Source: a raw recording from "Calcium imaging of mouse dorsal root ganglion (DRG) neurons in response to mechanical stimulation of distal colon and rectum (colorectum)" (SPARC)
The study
The authors remove mouse colorectum with its spinal nerves and dorsal root ganglia (DRGs) still connected, stimulate the colorectum mechanically and then chemically, and image the DRG neurons to learn which respond and at which spinal levels.

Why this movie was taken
It is one of many recordings, across mice and DRGs, made to survey responses; it was not picked for what it shows. It films an L5 DRG of a female mouse (16.7 weeks, saline group). VGLUT2 sensory neurons express the calcium sensor GCaMP6f (brighter when calcium rises). Only a small share of a ganglion's neurons serve the colon. The stimulus, read from the file name, is mucosal shear: fluid flow along the colorectal lining (20-30 ml/min in the record). Onset times are not recorded. Top: widefield fluorescence, reduced in size. Bottom: same field, aligned, showing each spot's rise over baseline relative to its surroundings (black none, white 4%), lightly smoothed; it hides field-wide changes, and focus shifts, movement or debris can light it up. Rings or crescents there during tissue shifts are probably dust. 175 frames, 0 to 34.8 s, one in 12 of 2100 kept, so brief events can be missed. Scale not recorded.

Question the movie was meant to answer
Does calcium change in any L5 DRG neurons during colorectal mucosal shear, and if so, where and when?

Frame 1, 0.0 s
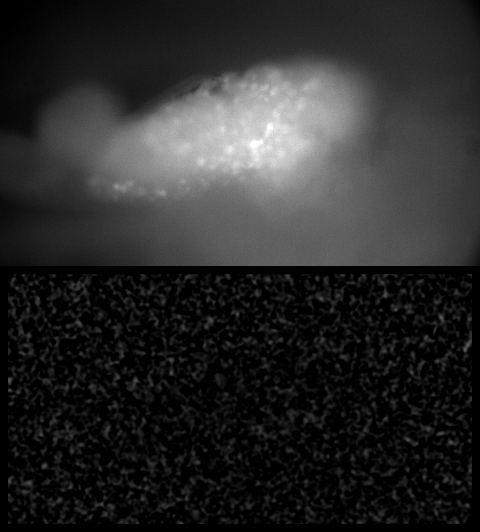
This L5 ganglion houses the cell bodies of sensory neurons whose peripheral axons run to hindlimb, skin and viscera and whose central axons enter the spinal cord; only a few are likely to serve the colorectum. Flow over the mucosa should deform endings in or near the lining. If mechanically gated channels depolarise them enough, spikes travel up the nerve, invade the soma and open voltage-gated calcium channels. GCaMP6f then brightens within tens to hundreds of milliseconds and, because calcium is cleared and the sensor unbinds more slowly, fades over roughly a second after a short burst. The experiment asks whether shear recruits any of these VGLUT2 neurons.

At present the ganglion looks quiet. Rounded somata stand out as bright spots along its upper edge, in a dense central cluster and in a string along the lower flank, but this brightness reflects sensor expression, resting calcium and focal depth, so the brightest cells are not necessarily firing. Deeper neurons probably merge into the diffuse glow. The rise-over-baseline map holds only fine speckle, as strong outside the ganglion as within it, with no soma-sized rise. Neurons already firing steadily could be hidden in the baseline, and whether flow has begun is unknown.

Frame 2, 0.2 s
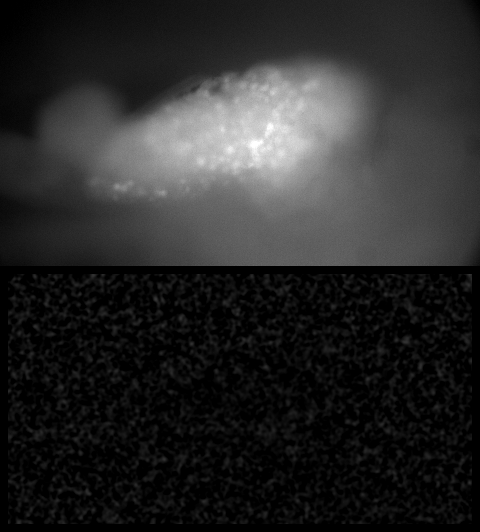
The L5 neurons stay quiet over these 0.2 s: no soma along the upper edge, in the central cluster or on the lower flank brightens above its surroundings. The interval is long enough for GCaMP6f to report the start of a burst, so no neuron resolved here appears to have begun a sizeable one. One or two spikes in a soma blurred by overlying tissue could still go unseen.

The faint patches in the rise map at the start have not persisted, and the speckle is weaker across the whole field, including outside the ganglion. A real somatic calcium rise should outlast 0.2 s and stay on the same cell, so this flicker is most likely camera noise. The silence says little yet about shear sensitivity, since flow may not have reached the mucosa.

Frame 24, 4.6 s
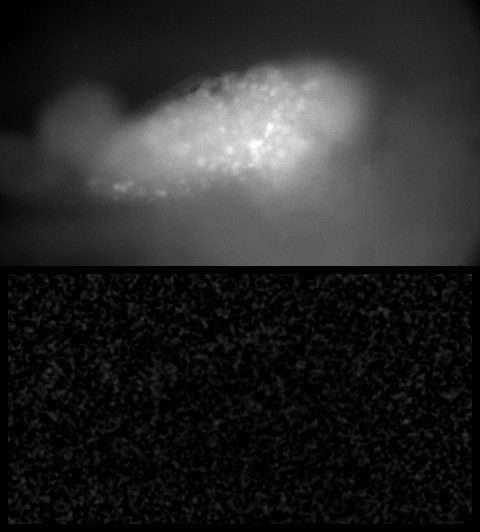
One L5 neuron probably fires briefly near 1.5 s, while the others remain silent through 4.6 s. A soma-sized spot inside the ganglion, near the end of the central cluster closest to the lower-flank string, is absent at 1.0 s, stands clearly above the speckle at 1.4 and 1.6 s, is fading at 1.8 s and is gone by 2.4 s. The rise is about 1% over baseline. Its quick onset and decay within a second fit one or a few spikes reaching the soma, followed by calcium clearance. Noise would not normally hold a compact spot in one place across successive moments, and the tissue does not jump then, so a neuron is the likelier source, although a single event cannot prove it.

No soma in the upper edge, central cluster or lower flank holds raised calcium, as a sustained discharge would require. The small event cannot be tied to shear, because nothing yet shows whether flow has begun; ongoing activity would look the same.

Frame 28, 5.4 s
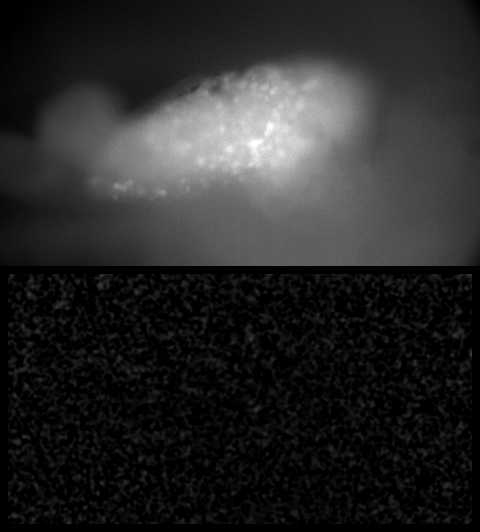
The L5 neurons show no detectable calcium change between 4.6 and 5.4 s, but the ganglion itself is nudged. Between 5.2 and 5.4 s it shifts abruptly by less than a tenth of a soma's width, while the dim tissue beside it moves much less, so this is probably a tug on the ganglion rather than a jolt to the microscope. Flow entering the colorectum could pull on the attached nerves: in a separate distension recording of this same ganglion, repeated step-like shifts fit the pressure steps. In two other shear recordings of the dataset the ganglion also makes a pair of small shifts about 22 s apart. Flow may therefore have started here, though the record cannot confirm it.

No soma in the upper edge, central cluster or lower flank brightens with the shift, and the cell that rose near 1.5 s stays quiet. That fits low background activity; in control mice in vivo, about a tenth of L4 sensory neurons were scored spontaneously active [PMC11017743].

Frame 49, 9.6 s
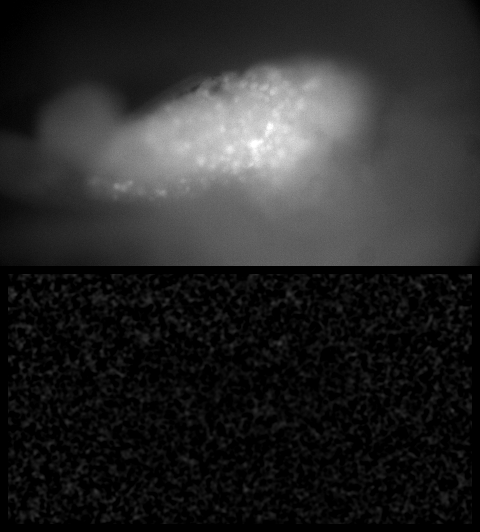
The L5 neurons remain quiet from 5.4 to 9.6 s: no soma in the upper edge, central cluster or lower flank gains calcium above the speckle and keeps it. The cell that rose near 1.5 s stays dark too, which a sparsely firing neuron would also do, so its silence does not make that earlier rise noise. The ganglion's overall fluorescence drifts down by a fraction of a percent, probably bleaching, which argues against a large shared calcium rise that the rise map would hide. After its small shift the ganglion eases slowly back, as pulled tissue might when it relaxes.

If that shift marked flow onset, about four seconds of shear have recruited no resolved neuron. The silence bears most on slowly adapting afferents, whose sustained firing should hold somatic calcium up. A rapidly adapting ending might fire only a few spikes at onset, and these could be missed. It remains possible that flow has not begun, or that the few colonic neurons lie too deep or are scarce here.

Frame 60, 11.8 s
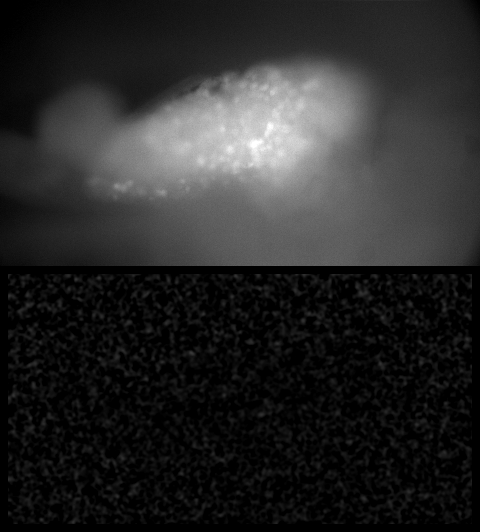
The L5 neurons stay quiet from 9.6 to 11.8 s. No soma in the upper edge, central cluster or lower flank gains calcium that lasts from one moment to the next, and the candidate cell from 1.6 s is still dark. The faint specks that appear change place each time, as noise would, whereas a burst of spikes should leave calcium raised in one soma for several hundred milliseconds.

The speckle is, if anything, weaker over the bright ganglion than over the dim tissue around it, probably because brighter tissue carries proportionally less camera noise. A moderate burst in a sharply focused soma should therefore stand out, so the silence is more convincing for these surface neurons than for deeper, blurred ones. It still cannot tell shear-insensitive neurons from neurons whose endings have not yet met the flow.

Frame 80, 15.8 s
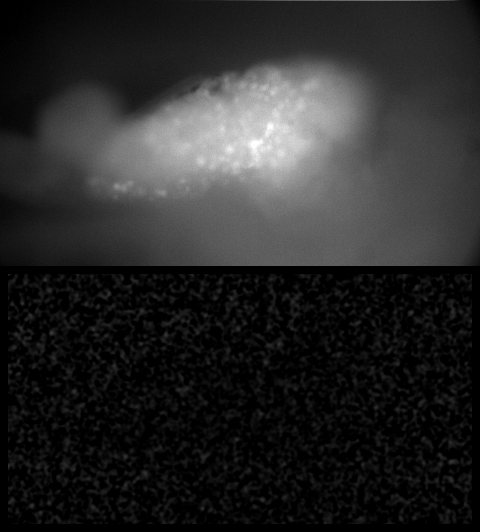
Nearly all L5 neurons stay quiet from 11.8 to 15.8 s, but the cell that rose near 1.5 s may have stirred again. At 12.4 to 12.6 s its position brightens weakly, about half as strongly as before, and it does so again, more doubtfully, near 15.4 s. Each rise is gone within a second. Either one alone is at the limit of the speckle, but their return to the same place fits single spikes in one sparsely active neuron. No soma in the upper edge, central cluster or lower flank gains calcium and holds it.

The somata keep their positions and sharpness to within a small slow drift, so a focus shift is unlikely to be hiding a response among the well-resolved cells. If flow began with the ganglion's small shift near 5.3 s, it has now run for about ten seconds without driving sustained firing in these neurons, which is plausible when so few are likely to serve the colon. These weak rises also come too late to look like a response to flow onset.

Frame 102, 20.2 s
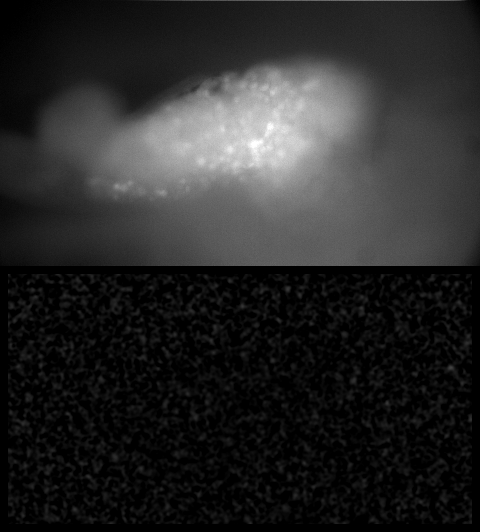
Most L5 neurons remain quiet, but one is probably firing sparsely and repeatedly. The soma-sized spot near the end of the central cluster closest to the lower-flank string rises weakly at 17.2 s, more clearly at 18.4 to 18.6 s, and most strongly at 19.6 s, when it reaches about 1% over baseline and takes roughly half a second to fade. It falls back to or near the speckle between rises. It sits exactly where the 1.6 s rise was, so the same cell is almost certainly responsible.

Random camera noise should not favour one location, and the rises do not coincide with any shift of the tissue, so local movement is unlikely. One or a few spikes at a time, with calcium cleared between them, fits better than sustained firing. The link to shear is open. If flow began near 5.3 s, this cell was active before it and has become livelier only after a delay of many seconds, which would suit irregular ongoing activity or slow recruitment better than a prompt mechanical response.

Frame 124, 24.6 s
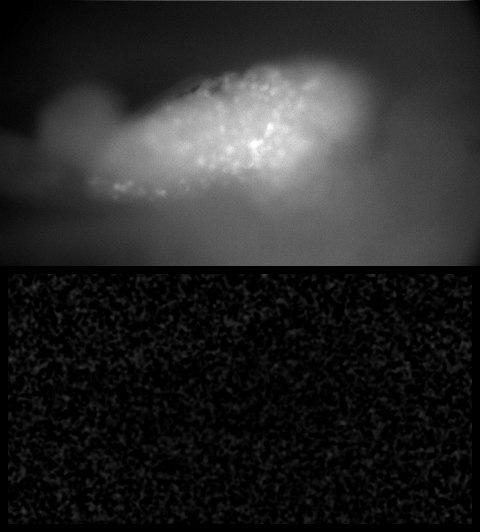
One L5 neuron is now very probably having repeated small calcium rises. The soma-sized spot near the end of the central cluster closest to the lower-flank string rises weakly at 21.6 s, strongly at 22.4 s, as high as at 19.6 s, and weakly again at 23.8 to 24.0 s, and is back near baseline by 24.6 s. Recurrence at one place makes camera noise unlikely, and sharper neighbouring somata do not light up with it, which argues against tissue movement.

The rise is only about 1% over baseline, perhaps because the soma is blurred under glowing tissue and much of the light there comes from other cells. Intermittent spikes or short bursts, with calcium cleared between them, would explain the pattern better than sustained firing. The rises have come every one to two seconds or so since 17.2 s, which could reflect shear drive or irregular ongoing activity.

A fainter spot beside the lower-flank string, strongest near 21.2 s and gone by about 22.4 s, may be a second neuron but does not clear the noise of that dimmer margin convincingly. The other resolved neurons stay quiet.

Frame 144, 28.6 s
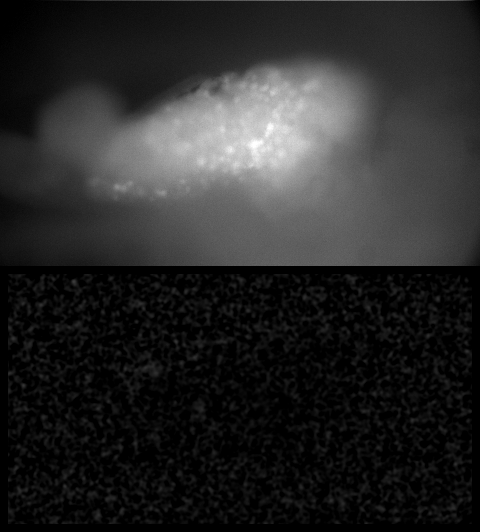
One L5 neuron is probably at its most active, with three separate calcium rises in about two and a half seconds. The soma at the lower-flank end of the central cluster rises at 25.4 s, again at 26.2 s before calcium has fully cleared, and again at 27.6 s, having dropped close to baseline near 27.2 s; it is fading at 28.0 s. Each rise takes a second or less to fall, so closely spaced spikes or short bursts fit better than one prolonged discharge.

Between 27.0 and 28.0 s the ganglion slips slightly back, about 22 s after its shift near 5.3 s. Paired shifts with this spacing appear in other shear recordings of the dataset, so flow has probably just stopped, though the record does not say. The 27.6 s rise falls within that slip and gives no sign that firing stops with the flow.

At 28.6 s the spot has become a broader haze, and a second diffuse patch lies near the ganglion's upper margin, toward the neighbouring rounded lobe. That patch and the edge around it brighten as the ganglion slips, so movement is the likelier cause. The sharply resolved somata stay quiet.

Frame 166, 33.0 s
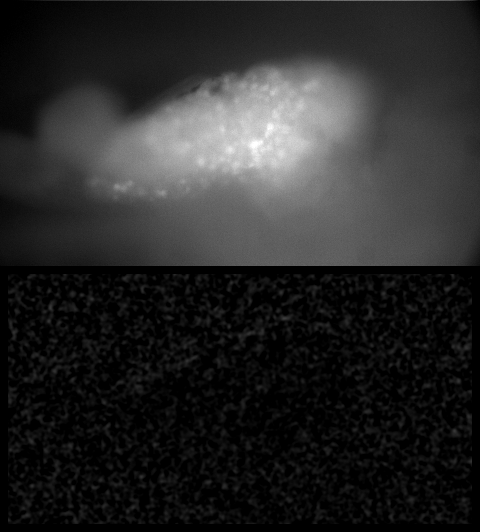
The recurring L5 neuron has quietened: the soma at the lower-flank end of the central cluster shows only one more calcium rise, at 30.6 to 30.8 s, similar in size to the one near 1.6 s, and is back in the speckle by 32.2 s and through 33.0 s. One or a few spikes could produce that. Earlier rises have not built into sustained firing, so calcium clears between events. If the ganglion's slip near 27.2 s marked the end of flow, this rise came more than three seconds after shear had stopped, so flow cannot be the cell's only drive. The quietening could mean an excitation that outlasts the stimulus and fades, or a chance lull in irregular activity.

The diffuse patch near the upper margin now looks like tissue movement. It is part of a faint band following the ganglion's edge, strongest around 32.8 s, the pattern expected when a steep brightness boundary sits slightly out of place. The sharply resolved somata remain quiet, so any shear response here is confined to very few cells.

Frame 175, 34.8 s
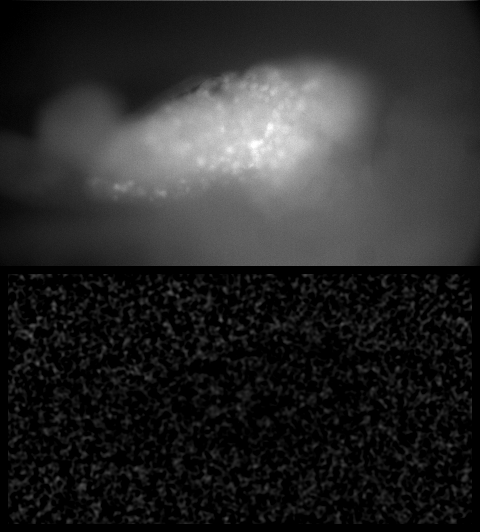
The L5 neurons end the recording mostly quiet. The recurring neuron at the lower-flank end of the central cluster shows no new calcium rise. One compact spot appears in the central cluster at 34.4 to 34.6 s, about 0.6% over baseline; it sits among the brightest somata, where a slight displacement would also show, and the recording ends before it could recur, so I would not count it as firing. The stronger speckle at 34.8 s covers the whole field and is noise; a shared calcium rise would not appear in this map anyway. The band along the upper margin fades without a lasting rise in any soma, in keeping with slight tissue movement.

Over the whole movie, one neuron very probably had repeated calcium rises of about 1%, near 1.6 s and then mainly between 17 and 31 s; the other candidates remain unconvincing. Its activity before and after the probable flow period favours irregular ongoing firing, perhaps raised by shear, over a locked response. Logged flow times and a repeat would be needed to tell. Silence elsewhere fits sparse colonic innervation, but deep or weakly firing neurons could have been missed.

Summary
This L5 ganglion holds the cell bodies of VGLUT2 sensory neurons. If shear depolarises an ending in the colorectal wall enough to fire it, spikes travel up the axon, invade the soma and open calcium channels, and GCaMP6f brightens. Nearly all resolved somata, along the upper edge, in the central cluster and on the lower flank, stayed flat from 0 to 34.8 s. One soma-sized spot at the lower-flank end of the central cluster rose near 1.6 s, possibly stirred near 12.5 and 15.4 s, then rose repeatedly at 17.2, 18.6, 19.6, 21.6, 22.4, 23.8, 25.4, 26.2, 27.6 and 30.7 s, always in the same place. Most rises were about 0.6 to 1.2% in the rise map and largely gone within a second, as expected if one neuron fired one or a few spikes at a time and cleared its calcium between them. The ganglion shifted slightly near 5.3 s and slipped back near 27.2 s, possibly as flow started and stopped. Diffuse patches near the upper margin from about 28 s were more likely that movement. The ganglion ended mostly quiet.

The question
Calcium very probably changed repeatedly in one L5 neuron, at the lower-flank end of the central cluster, near 1.6 s and mainly between 17 and 31 s; 19.6, 22.4, 26.2 and 27.6 s are the best evidence. The rises did not track tissue movement. No other neuron responded convincingly; spots beside the lower-flank string near 21 s and in the central cluster at 34.6 s stay doubtful. Whether shear caused the activity is not settled. If flow ran from about 5.3 to 27.2 s, the cell fired before it, was silent for its first seven seconds, and fired once more than three seconds after it. The same spot also brightened late in a separate distension recording of this ganglion, during and after the last step, so shear is not needed for it to fire. Earlier work in this kind of preparation found only 7 of 791 colorectal afferents in L5, all high-threshold muscular and none of a shear-responsive class [PMC6513768]. Deep cells, single spikes, events between kept frames and neurons already firing steadily could have been missed.

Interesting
1. The neuron's rises were intermittent, most frequent late in the probable flow period, and did not build into a plateau. This could mean irregular ongoing firing, or a slow recruitment by flow that briefly outlasts it. I have fairly high confidence that it is neuronal, and low confidence in any link to shear. Extract its trace from all 2100 frames of this and the distension recording, compare it with logged flow, repeat flow on and off, then cut the colonic nerve.

2. The brightest somata mostly stayed flat, so resting brightness did not predict activity. It may reflect sensor expression, resting calcium or depth. I am fairly sure of the flatness in these frames, but not of its cause. Brief electrical stimulation of the nerve root would show whether these cells can conduct spikes and report calcium.

3. The ganglion's two small shifts lie about 22 s apart, and two other shear recordings in the dataset show pairs with nearly the same spacing. The likely cause is flow switching on and off and tugging the attached nerves, which would supply the missing stimulus times. Confidence is moderate, since the later shift is small and other handling could move the tissue. Comparing the shifts with the pump log across all shear recordings would test it.

